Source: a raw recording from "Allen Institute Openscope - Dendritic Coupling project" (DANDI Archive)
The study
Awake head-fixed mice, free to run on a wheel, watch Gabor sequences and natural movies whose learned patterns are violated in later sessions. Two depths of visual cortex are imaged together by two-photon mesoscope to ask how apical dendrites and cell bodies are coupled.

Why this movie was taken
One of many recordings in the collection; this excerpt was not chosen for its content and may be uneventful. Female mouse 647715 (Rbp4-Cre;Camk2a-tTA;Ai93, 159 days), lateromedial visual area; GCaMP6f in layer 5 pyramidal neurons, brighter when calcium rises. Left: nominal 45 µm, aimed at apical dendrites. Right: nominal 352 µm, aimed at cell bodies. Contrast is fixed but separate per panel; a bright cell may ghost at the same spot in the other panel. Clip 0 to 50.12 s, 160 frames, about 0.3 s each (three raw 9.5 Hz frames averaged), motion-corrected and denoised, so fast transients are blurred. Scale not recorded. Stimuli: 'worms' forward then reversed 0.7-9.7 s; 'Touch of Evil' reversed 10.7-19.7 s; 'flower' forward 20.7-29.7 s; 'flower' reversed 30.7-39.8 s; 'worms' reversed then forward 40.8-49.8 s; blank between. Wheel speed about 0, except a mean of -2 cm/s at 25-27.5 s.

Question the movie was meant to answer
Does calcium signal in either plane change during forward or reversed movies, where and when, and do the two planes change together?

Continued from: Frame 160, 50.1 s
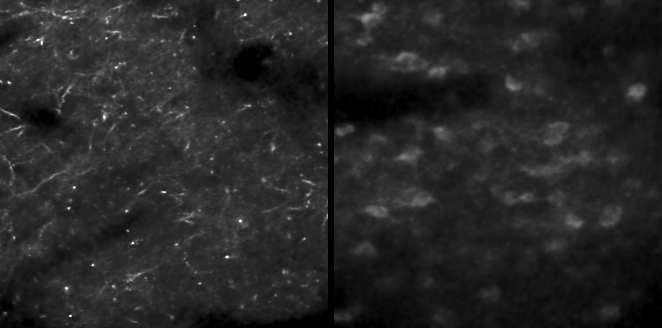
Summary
Layer 5 pyramidal neurons combine local and feedforward input near the soma with feedback reaching the apical tuft; GCaMP6f reports the resulting calcium entry. Over this movie, somata mostly fired sparsely and in turn, and dendritic branches lit up in brief groups. One soma was already active before the first film (0.3 s). The spindle cell burst repeatedly during the first "worms" block (3.2, 5.0, 6.3, 8.2 s) and again in the last (42.5, 48.2 s), but stayed near baseline in "flower". A lull spanned the first blank. During reversed "Touch of Evil" a soma below the deep gap fired twice (12.0, 13.6 s), with one dendritic group following its second burst (13.9 s). Both planes were most active late in forward "flower": overlapping dendritic groups and several intense somata from 26.2 to 27.7 s, partly during wheel movement, then a tuft-like arbor at 29.3-29.6 s. Activity became sparse again by 35.6 s, and a smaller joint event followed at 37.8-38.4 s with the mouse still. Sequential firing continued through the last block, and both planes were quiet by 50.1 s.

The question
Partly answered. Calcium clearly changes in individual somata and dendrites during forward and reversed films, but also before stimulation (0.3 s) and in blanks (one soma at 30.3 and 40.3 s). Neither plane as a whole responds to onset, offset or direction; events are no denser just after film onset than at other times. Single cells do follow the films. Two somata fire together at matching images of forward (22.4 s) and reversed (38.1 s) "flower", and did so in another recording of this mouse three days earlier. Across the first 4.5 s of forward "flower", the eight somata active on both days repeated their timing (mean correlation 0.69, against 0.15 when cells were shuffled). One superficial spot and short branch lit about half a second after three of five film onsets (1.3, 31.2, 41.3 s).

The planes rise together at 26.5-27.4 s and 37.8-38.1 s. They separate at 28.1 s (strong soma, quieting dendrites) and 44.4 s (dendrites without a matching soma). Same-cell coupling is not shown: the arbor's candidate soma fired again at 34.7 s without it, no trunk links the planes, ghosting complicates overlap, and wheel movement confounds one period. Unmatched dendrites probably belong to unimaged somata, since tuft events without somatic partners are rare in primary visual cortex [PMC6974354].

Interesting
1. The two somata at 22.4 and 38.1 s seem tuned to particular images whichever way "flower" runs. A far-side dendritic branch joined them at 38.1 s and, on the other day, in both directions, although it was silent in forward "flower" here. Confidence is fairly high for the somata and moderate for the branch. Brief, reliably timed firing to movies is known in primary visual cortex [PMC8397750]. Average many repeats of each direction, and trace the branch to its soma.

2. Dendritic groups were recruited in overlapping succession from 26.2 to 27.4 s. This could mean feedback reached different tufts in turn. The sequence is clear; its cause is uncertain. Repeat the film in matched still and running periods, and image axons from higher visual areas.

3. The spindle cell fired strongly only during "worms", in this clip and in the other recording, in either direction. Its bursts were unevenly spaced (1.3-1.9 s), so film features are likelier than an intrinsic rhythm. Confidence in selectivity is moderate, with only a few presentations. Compare many repeats of all films with grey screen, and map its receptive field.

